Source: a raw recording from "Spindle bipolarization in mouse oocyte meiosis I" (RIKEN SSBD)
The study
Mouse oocytes build their spindle without centrosomes, so no ready-made pair of poles marks its two ends. The authors ask which structures help the spindle become bipolar, and test the part played by kinetochores, the chromosome sites that bind microtubules, by deleting the kinetochore protein Ndc80 in the oocyte.

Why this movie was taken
It is one of several live recordings of Ndc80f/f Zp3-Cre oocytes (Zp3-Cre deletes Ndc80 in the oocyte), collected alongside Ndc80f/f controls. It was not chosen for what it shows. Left panel: confocal fluorescence, EGFP-Map4 (microtubules, green) and H2B-mCherry (chromosomes, magenta), a maximum projection of 11 planes 4 µm apart, so depth is lost. Right panel: transmitted light, middle plane only. The field is 53 µm wide (0.119 µm per pixel in the file). 149 frames, about 4.99 min apart, 0 to 738.6 min; the stage at time 0 is not recorded. 31 frames are missing and black. Jumps of the whole field are probably the microscope re-centring on the chromosomes. Images are smoothed, gamma 0.8, with one fixed contrast per channel; bleaching is uncorrected.

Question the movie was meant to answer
How do microtubules and chromosomes become arranged over time in an oocyte with Ndc80 deleted, and what shape does any spindle take?

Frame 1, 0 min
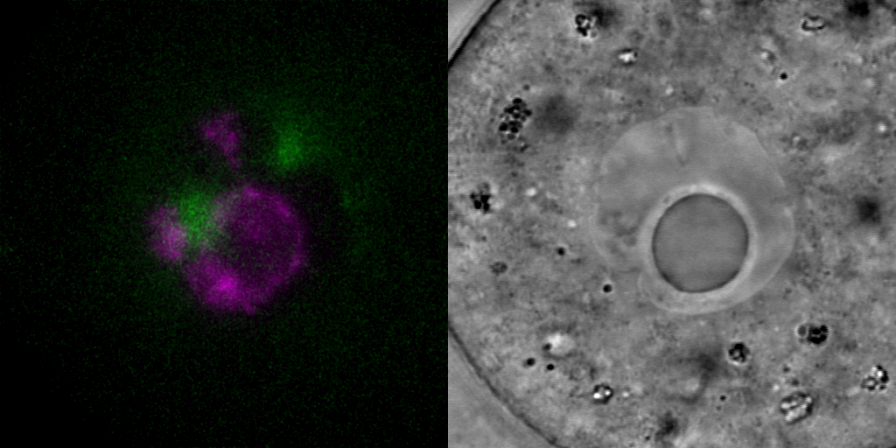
This is a fully grown mouse oocyte, still holding its meiotic chromosomes inside a large nucleus, the germinal vesicle. When meiosis resumes, the nuclear envelope breaks down and the oocyte must build a bipolar spindle without centrosomes. In normal oocytes, many acentriolar microtubule-organizing centres (MTOCs) and chromatin-driven nucleation supply microtubules, while motors and crosslinkers sort these into two poles. Kinetochores bind microtubules through the Ndc80 complex; here Ndc80 has been deleted, so the movie asks whether microtubules can still settle into two stable poles, and whether chromosomes can align, without that attachment.

The oocyte appears to be at late prophase I, before envelope breakdown: transmitted light shows a smooth, organelle-free nucleus about 24 µm across with a clear boundary and a large round nucleolus. H2B marks chromatin rimming the nucleolus, with a few separate clumps nearby, the surrounded-nucleolus arrangement typical of oocytes competent to resume meiosis. Map4 is concentrated in two diffuse foci, probably MTOCs with short microtubules on the nuclear surface; the projection overlays them on the nucleus, so they need not lie inside it. No spindle exists yet, and loss of Ndc80 would not be expected to show at this stage.

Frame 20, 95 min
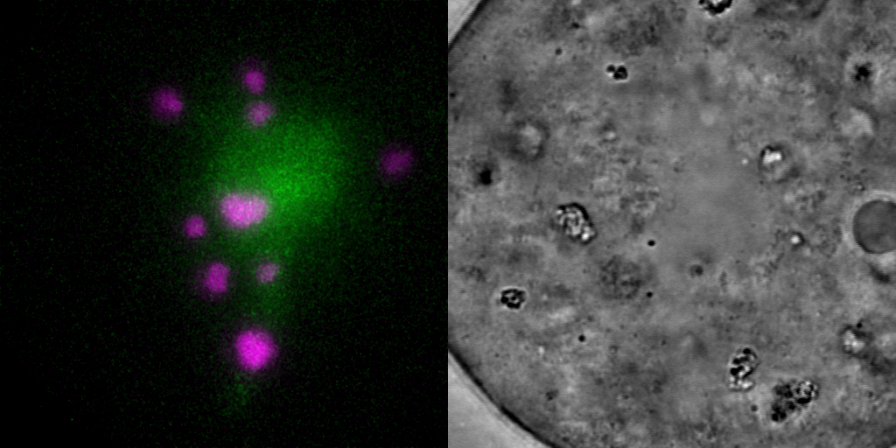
The oocyte has resumed meiosis and begun assembling microtubules, but its chromosomes scatter well beyond them instead of staying on their surface. By 15 min the large nucleus and nucleolus are no longer visible and H2B-marked chromatin has compacted, consistent with envelope breakdown. By 30 min Map4 has merged from separate foci into one brighter, rounded mass with chromosomes in and around it: the microtubule ball expected early in acentrosomal assembly, fed by MTOCs and chromatin.

The chromosomes then move outward. Between 30 and 50 min they condense into compact clumps at the edge of the mass, and between 50 and 65 min the largest cluster divides into two clumps. Their projected spread, edge to edge, grows from about 21 µm at 35 min to 36 µm by 95 min. Moving to the ball's surface is itself normal, because chromosomes travel along it to form the prometaphase belt (PMC12457643); but in a control oocyte of this dataset they stay within about 23 µm, on the ball. Plus-end-directed motors on chromosome arms probably push them outward here, with no Ndc80-based attachment to hold them, although this movie alone cannot show that.

The microtubule mass has become irregular and lopsided, with a faint extension toward one outlying clump, but has no two clear poles.

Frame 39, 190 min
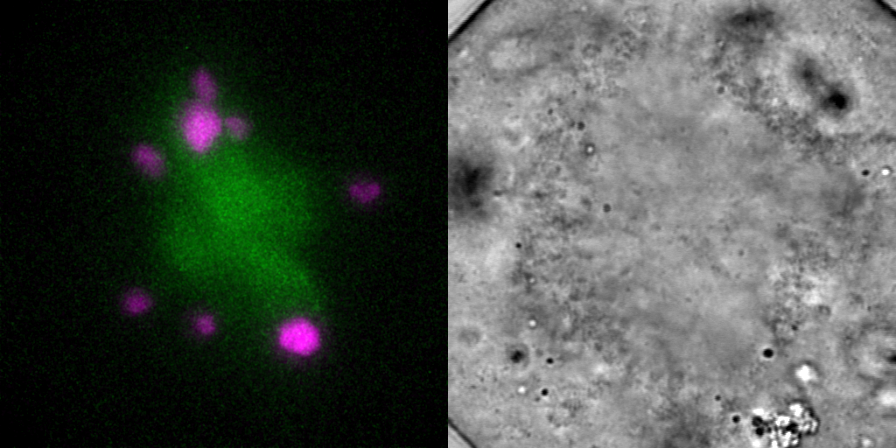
The oocyte's microtubules grow toward scattered chromatin rather than forming two balanced poles. By 110 min the faint extension has become a broad Map4-positive arm, about 25 µm from the centre of the mass to a large chromatin clump at its tip. The arm bends and narrows through 160 to 175 min, then by 190 min the clump lies closer to a broad, lobed mass. Chromatin-driven nucleation and plus-end motors on chromosome arms could build and pull out such an arm.

Some chromosomes also seem to regroup: a small clump nears the one at the tip at 175 min and is no longer separate at 190 min, while others gather around a second large clump at the opposite end. That second clump fades from view at 125 to 130 min and is back at full brightness by 140 min, so chromosomes move in and out of the imaged depth, and overlap could equally mimic the merger. Other clumps remain isolated, and none form a central plate.

This elongation is therefore not clear bipolarity. In mouse oocytes, Ndc80 recruits the antiparallel crosslinker Prc1 to kinetochores, which promotes spindle bipolarization by KIF11 (PMC12214816); losing it probably weakens the sorting of microtubules into two poles.

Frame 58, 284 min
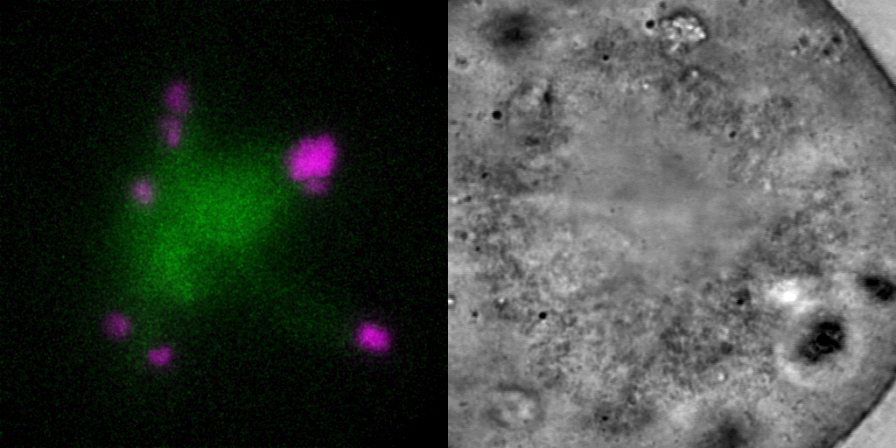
The oocyte's microtubules stay in one dense mass that keeps changing shape with the chromosomes around it, so no lasting spindle axis forms. By 240 min Map4 has stretched toward the larger chromatin clump, and the long axis turns as that clump shifts. The clump approaches a lone chromosome clump, from about 21 µm in projection at 190 min to near contact by about 264 min, and stays beside it to 284 min. Chromatin-driven nucleation or shared microtubules may draw them together, though overlap in depth remains possible. The grouping is not general: small clumps that had gathered beside it are now separate.

The large clump at the tip of the arm disappears between 195 and 200 min, leaving a body with about a third of its H2B signal, and the total H2B in view falls. It probably left the imaged depth and uncovered a smaller clump that had overlapped it. This smaller clump then moves outward from roughly 15 to 23 µm from the mass centre, trailing only a faint Map4 strand; plus-end motors along this thin bundle probably push it out. At about this time a control oocyte in the dataset already has a two-ended spindle with chromosomes across its middle. Here the visible clumps sit at the edge of the mass or beyond it and none form a plate, as expected if Ndc80-based attachment is missing.

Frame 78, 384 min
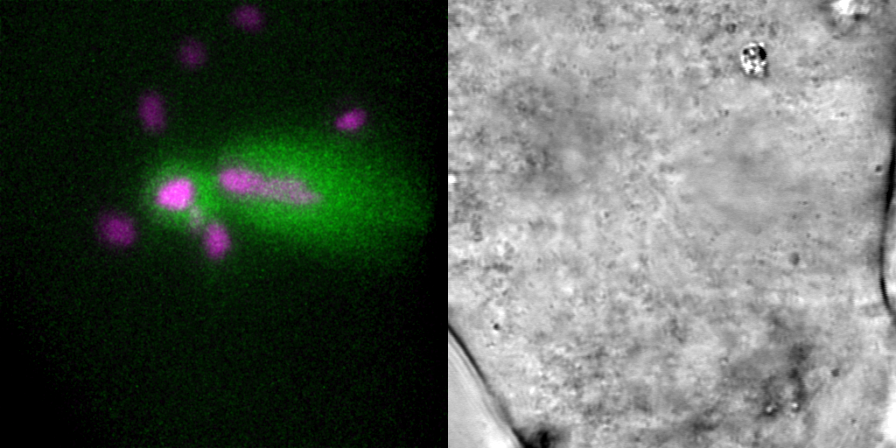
The oocyte's microtubule mass breaks into several chromatin-directed arms, stays multipolar until about 364 min, then re-forms as one elongated body. At 319 min Map4 separates into a rounded focus beside one large clump and a longer arm pointing away; from 334 min arms reach two clumps, with fainter strands toward others, and by 359 to 364 min arms diverge toward chromosomes on several sides. This multipolar form probably reflects local nucleation and motor-driven sorting around each chromatin group, without kinetochores to coordinate one axis.

Between 364 and 384 min the arms fade and Map4 fills a tapered body roughly 25 µm long, with chromatin over it for about 12 µm along its length, not across it as a plate. A compact clump with its own Map4 halo sits at one end; several others remain outside. Not all chromosomes can be followed: one large clump fades at 294 to 299 min as another appears at the opposite side, that one fades in turn by about 334 to 344 min, and both are in view only from 369 min, so chromatin is rolling through the imaged depth.

The oocyte margin beside the Map4-rich end flattens at 369 min and turns inward by 384 min, probably the first cortical contraction. Whether the Map4 body is a bipolar spindle, or stretching as anaphase starts, remains unclear.

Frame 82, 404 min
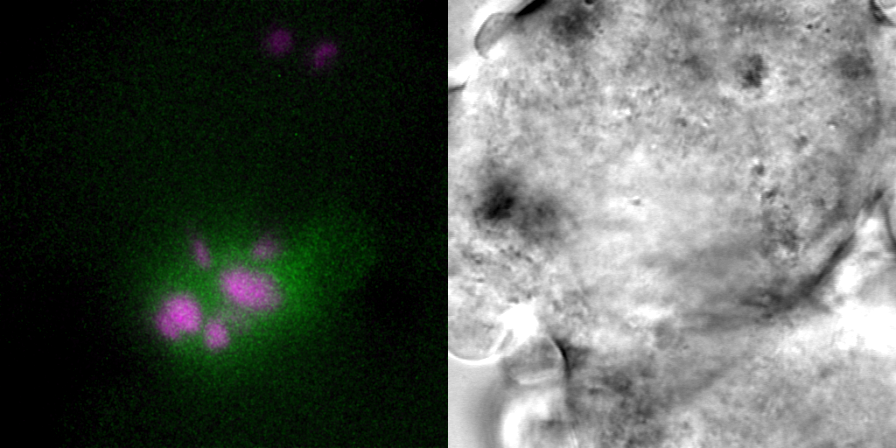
The oocyte now begins to divide, although its chromosomes have not separated into two matched sets. In transmitted light, the margin faced by the Map4-rich end is already indented at 389 min, a deep cleft enters there at 394 min, and by 399 min a boundary spans the oocyte between opposing notches, with blebs at its margin; it is still present at 404 min. This stepwise ingression fits actomyosin furrowing at meiotic exit better than a focal shift or an adjacent cell, and the large lobes suggest more than a small polar body. A second Ndc80-deleted oocyte in the dataset also deforms into large lobes and blebs at about 390 to 410 min, whereas a control enters anaphase only near 510 min. Depleting Spc24, another subunit of the Ndc80 complex, removes Mad2 from kinetochores and speeds meiosis I (PMC5342138), so the spindle checkpoint is probably too weak here to hold misaligned chromosomes back.

Map4 dims and its tapered body becomes diffuse, consistent with microtubule disassembly or loosening. The chromatin streak shortens into an oval, arguing against sustained anaphase stretching, though tilt could contribute. Nearby clumps draw inward, and one joins the large clump in projection by 404 min. Two outlying clumps lie farther away, about 35 µm from it, perhaps carried by cytoplasm as the oocyte deforms.

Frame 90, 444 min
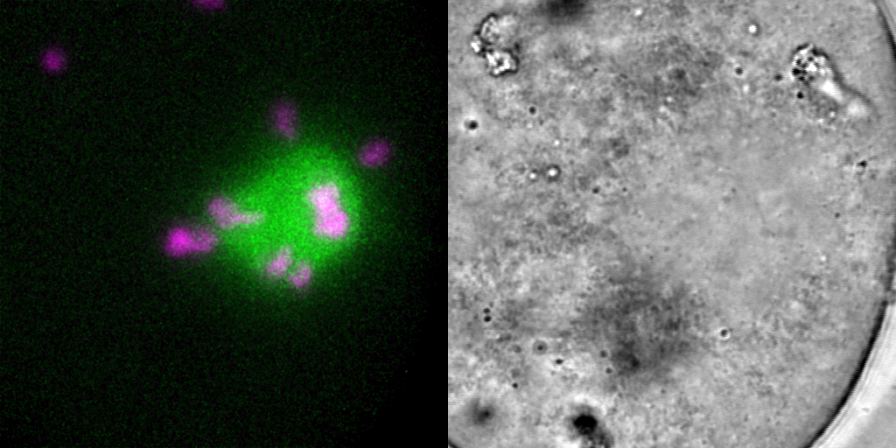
The oocyte is rebuilding a microtubule mass and scattering its chromosomes again, as if it had left meiosis I and were entering meiosis II. The cleft still spans the oocyte at 414 min, so it was not a momentary focal effect. At 419 min the focal plane jumps and the margin in view is smooth, with a curve no tighter than before furrowing. A half-sized cell would curve more, so a lasting equal split is unlikely; furrow regression, or loss of a smaller lobe out of view, both remain possible. Until 434 min a faint Map4 tail points from the mass toward the margin, perhaps a remnant of the earlier tapered body.

H2B brightens from 404 to 419 min, so the earlier Map4 dimming was partly focus or depth. After that H2B changes little while Map4 keeps rising to 444 min, suggesting real microtubule regrowth, probably driven by returning CDK1 activity. A second Ndc80-deleted oocyte in the dataset also regains a bright microtubule ball after furrowing.

Chromatin clumps first ring the mass. They then loosen: the clump opposite the largest one resolves into two by 439 min, and the largest becomes bilobed. Between 439 and 444 min the outermost piece jumps away, widening its distance from the largest clump from about 13 to 18 µm, and two small clumps leave the dense microtubules. This repeats the early dispersal, consistent with unanchored arms being pushed outward. The mass is broad, with no two poles or plate.

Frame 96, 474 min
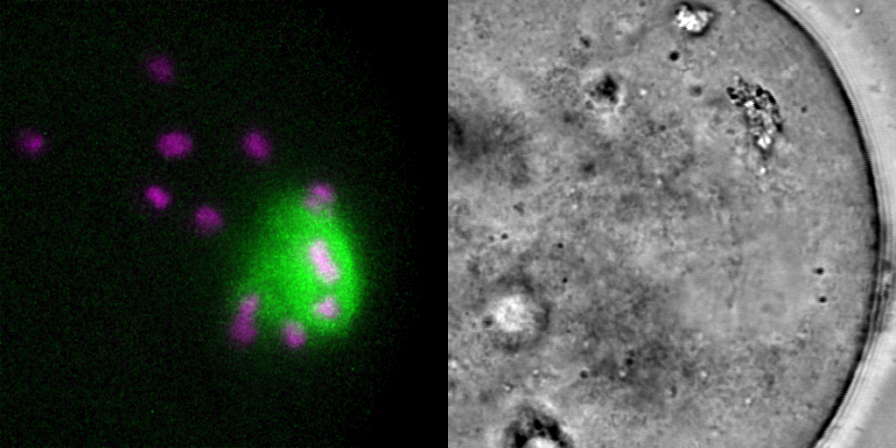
The oocyte keeps one dense microtubule mass, which draws back from its outlying chromosomes as the clumps break up further. A tapered end and faint Map4 strand still point toward the outlying group at 454 min; by 459 min the taper is gone and only a faint strand remains beyond the mass, and by 474 min no strand is evident and Map4 is brightest along the side facing the nearby oocyte margin. A small clump inside the taper reaches its edge and probably ends up outside by 474 min, though the gap after 459 min makes tracking insecure.

The largest clump sheds a piece that moves steadily from about 4 to 6 µm away between 454 and 474 min, so chromosomes also separate within the mass. Loose associations are probably failing without Ndc80-based attachments.

Six outlying clumps now show no visible Map4 halo. Chromatin alone therefore does not sustain many microtubules at these sites; MTOC material is probably concentrated in the main mass. Several chromosomes lie along its margin-facing side, but without two opposing poles this is not a metaphase plate.

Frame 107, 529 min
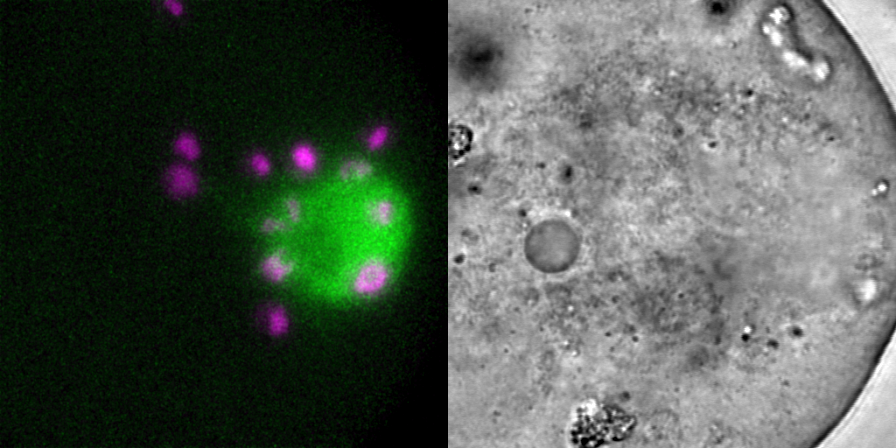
The oocyte's microtubule mass rounds up, stretches and nearly rounds again while the chromosomes inside it move to its rim, so no axis lasts. The Map4 body goes from a tapered shape at 474 min to a near-round ball about 15 µm across by 494 min, is oval at 509 min (about 17 by 13 µm), and is close to round again by 529 min. The large chromatin bar inside compacts, then becomes branched by 509 min. By 529 min a hollow clump and a smaller one lie about 8 µm apart at the rim, perhaps after the bar split, though the 20-minute gap leaves this unproven.

Nearly all chromatin now rings or lies outside the ball, whose middle has weaker Map4. Outward pushing on chromosome arms, unopposed by Ndc80-based attachments, could produce this, much as after the first envelope breakdown. A spindle seen end-on, with chromosomes belted around it, could look similar in projection.

Some microtubules also lie apart from the ball: a blurred chromatin clump has faint Map4 beside it at 484 min, and a short Map4 streak lies well away from the ball at 509 min. Both are probably near the limit of the imaged depth, but they show that the main mass does not hold all the microtubules. Some outlying clumps line up toward the ball at 509 min, yet several remain outside at 529 min, so any recapture is incomplete. The oocyte margin in view shows no cleft.

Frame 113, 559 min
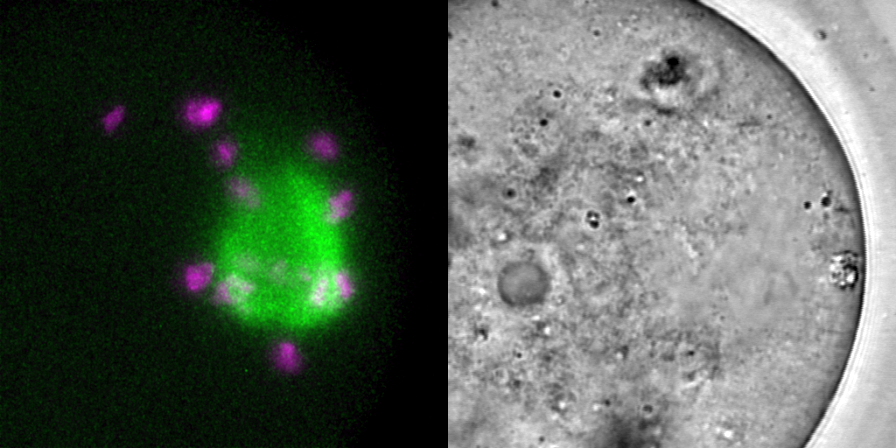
The oocyte's microtubule ball regains a long axis, and some chromosomes now lie across it, but the structure remains one-sided. The Map4 mass lengthens from about 16 to 19 µm, tapering at one end and staying broad and blunt at the other, so microtubules are probably being gathered into one rough pole only. Small chromosomes inside form a short row by 554 min and by 559 min lie almost level with the two large rim clumps, near the blunt end. This lends some support to the belt-like arrangement proposed earlier, now perhaps seen from the side after rotation; it is not a centred plate.

Chromosomes outside move both ways. One approaches the rim clump from about 14 to 4 µm between 539 and 559 min, and another reaches the Map4 edge, whereas the brightest outlier probably moves away between 539 and 549 min. Faint strands may guide capture, but without Ndc80 the links probably remain unstable. The hollow clump resolves into two adjacent bodies, through separation or a changed viewing angle.

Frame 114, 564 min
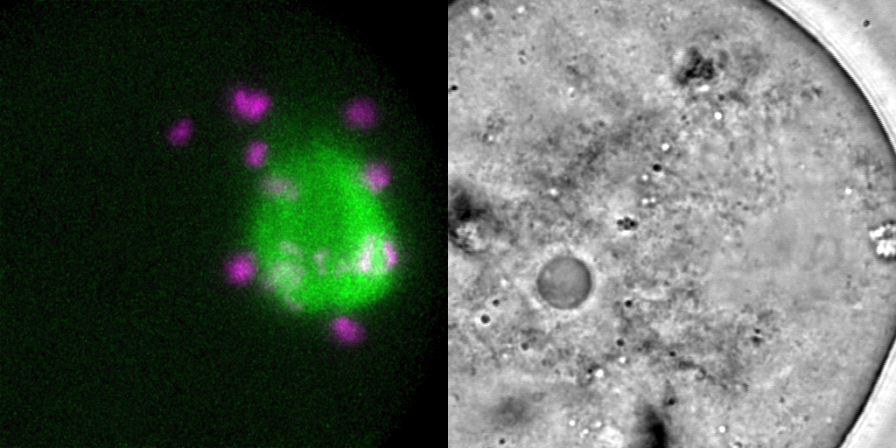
The oocyte keeps its one-sided microtubule mass, with no sign that a second pole is forming. Map4 remains broad and blunt near the chromosome row, while the other end fades gradually instead of sharpening into a focused pole. The mass and most surrounding chromosomes turn together by several degrees. Cytoplasmic features turn the same way, so much of this is probably rotation of the whole oocyte, not spindle remodelling.

The clearest independent movement is by the most distant chromosome clump, which comes about 4 µm closer to the chromosomes at the Map4 edge in five minutes. The brightest outlier and its neighbour barely change their spacing, so this is not a general gathering. Weak microtubules below detection could pull the distant clump inward, though cytoplasmic flow could also carry it.

The small chromosomes still lie between the two large rim groups. One group now looks paler and more diffuse within Map4, probably through a change in depth or tilt. This supports a persisting belt, but not stable alignment on a bipolar spindle.

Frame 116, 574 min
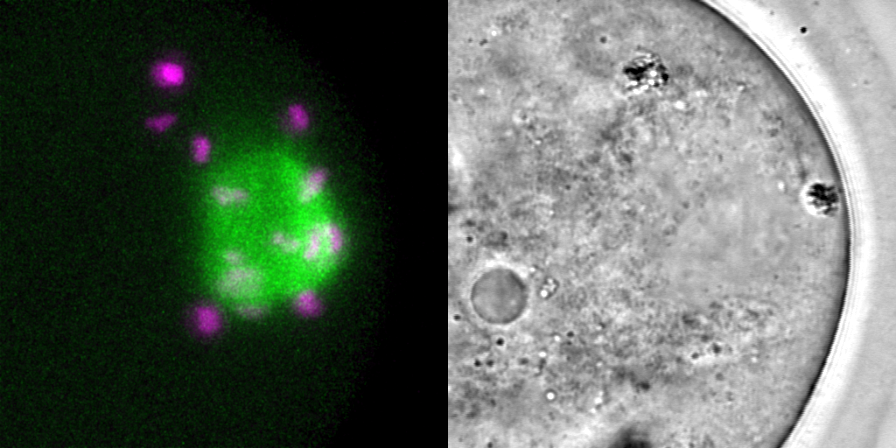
The oocyte's chromosome row begins to come apart, and the microtubule mass loses part of its taper without gaining a second pole. The small chromosomes stay close to one rim group, while their gap from the other widens from about 3.5 to 5.5 µm, and the row turns by roughly 15°. Cytoplasmic landmarks turn little between 564 and 574 min, so whole-oocyte rotation is a poor explanation this time. Shifting depth could still contribute, but the belt proposed earlier now looks less stable.

Outside the mass, chromosomes move in opposite directions. Measured from the clump nearest the Map4 edge, the formerly most distant clump closes from about 10 to 6 µm, while the brightest outlier retreats from about 6 to 10 µm. Simple bulk flow would not easily do both; separate weak microtubule links, or rolling in depth, might. Two other chromosomes come to touch or overlap the Map4 edge, so capture probably continues alongside loss, as expected when arms interact with microtubules but Ndc80-based attachments are missing.

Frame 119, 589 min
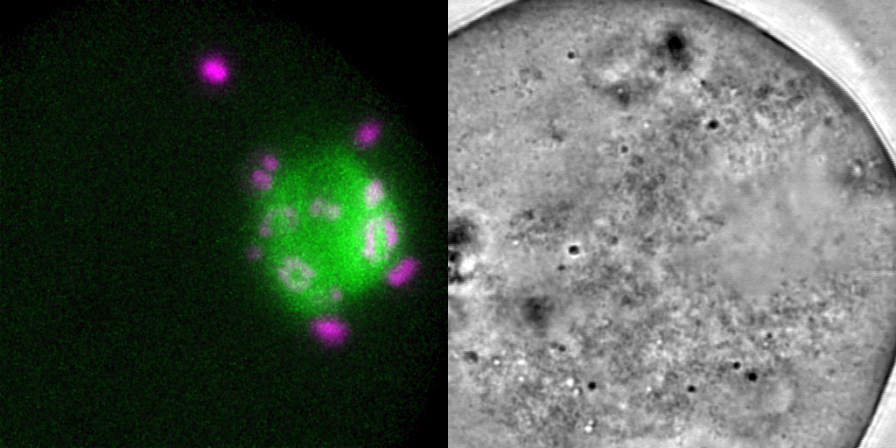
The oocyte's chromosome row has largely broken up, and its microtubules remain one broad, unfocused body with no opposing poles. Map4 is still brightest beside the rim group facing the nearby oocyte margin, while the small paired bodies that probably formed the row now lie about 6 to 7 µm from that group. This further weakens the earlier belt interpretation, although the transmitted-light plane has changed and tilt or depth could contribute.

H2B now resolves hollow rings, the clearest about 4 µm across. These could be ring bivalents still held by chiasmata, or several chromosomes around a microtubule-filled core; the sharper view need not mean that they have just formed.

The opposite movements outside continue: two outliers close from about 5.6 to 2.3 µm apart beside the Map4 edge, while the brightest retreats from about 10 to 14 µm from the nearer one. Without Ndc80, capture by weak lateral or arm contacts probably helps some chromosomes return but cannot gather them all.

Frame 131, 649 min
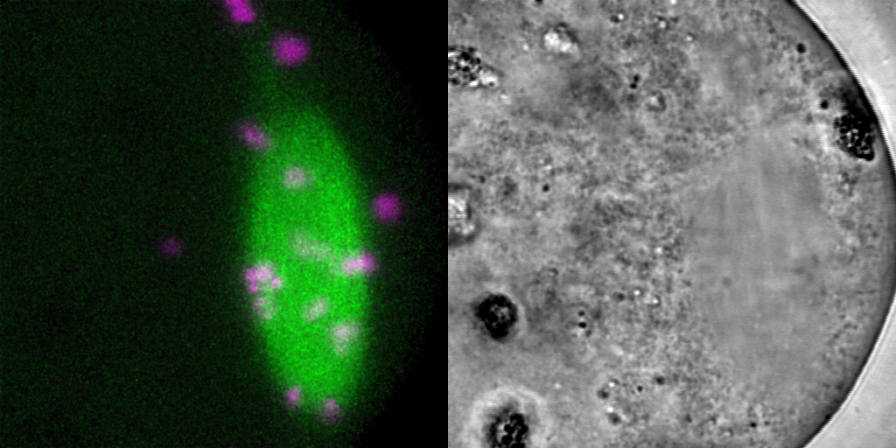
The oocyte's microtubules have reorganized into one elongated spindle with two tapered ends, the most bipolar shape so far, but it does not align the chromosomes. The Map4 body lengthens from about 20 to 35 µm between 589 and 619 min while narrowing from about 17 to 13 µm, then largely holds this length to 649 min. The narrowing, together with an elongated organelle-free zone with faint lengthwise striations in transmitted light, argues against tilt alone. Antiparallel sliding, probably by kinesin-5, could sort microtubules this way without Ndc80.

Because this follows furrowing and microtubule regrowth, the spindle is probably that of meiosis II. In mouse oocytes, bipolar assembly in meiosis II does not rely on kinetochores as meiosis I does (PMC12214816), which would explain why two ends form only now. A second Ndc80-deleted oocyte in the dataset passes through the same order: lobed furrowing, a ball, then a long spindle with chromosomes left outside. Oocytes whose Ndc80 cannot stabilize attachments also make overlong spindles (PMC12214816), so missing attachments may permit the stretch.

The ring-like rim group loosens, and chromosomes spread along the spindle, some close to one end. This is neither a metaphase plate nor separation into two anaphase sets. Microtubules first grow toward the brightest outlier, but the gap widens again after 619 min. Other chromosomes remain outside, including one apparently shed sideways by 649 min, so two-ended shape comes without reliable chromosome capture.

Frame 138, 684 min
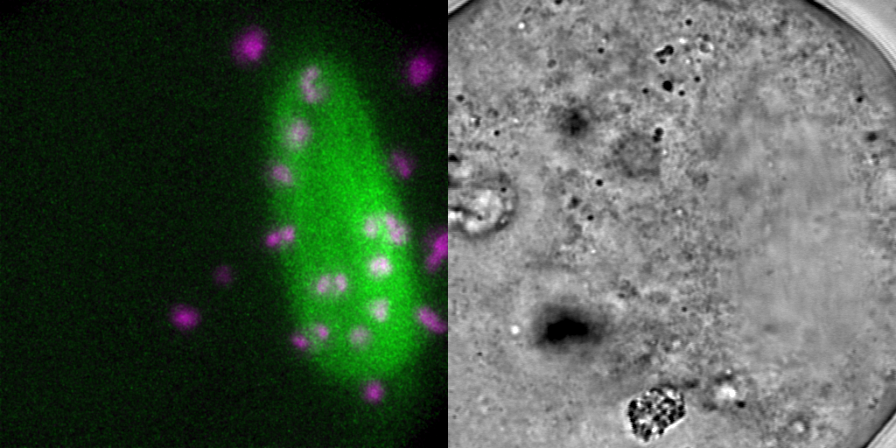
The oocyte keeps its elongated spindle for another 35 minutes, so the long axis is lasting, but its ends become unequal. Map4 stays a little under 40 µm long, while the end that holds more chromosomes broadens into a blunt pole and the other stays tapered. Probably sliding between microtubules maintains the length while pole focusing remains weak.

Chromosomes are still gained and lost. A group just outside the tapered end at 669 min is probably the pair lying along its flank by 674 min, which then moves further along the spindle. Meanwhile a clump on the margin-facing edge leaves after 674 min and lies about 4 µm outside by 684 min, and another passes beyond the blunt pole.

Several bilobed bodies lie across the spindle axis, not stretched along it, as expected without Ndc80-based tension toward opposite poles. Roughly twenty bodies are visible, which could be bivalents or homologues left after a division, so the count does not settle whether meiosis I was completed.

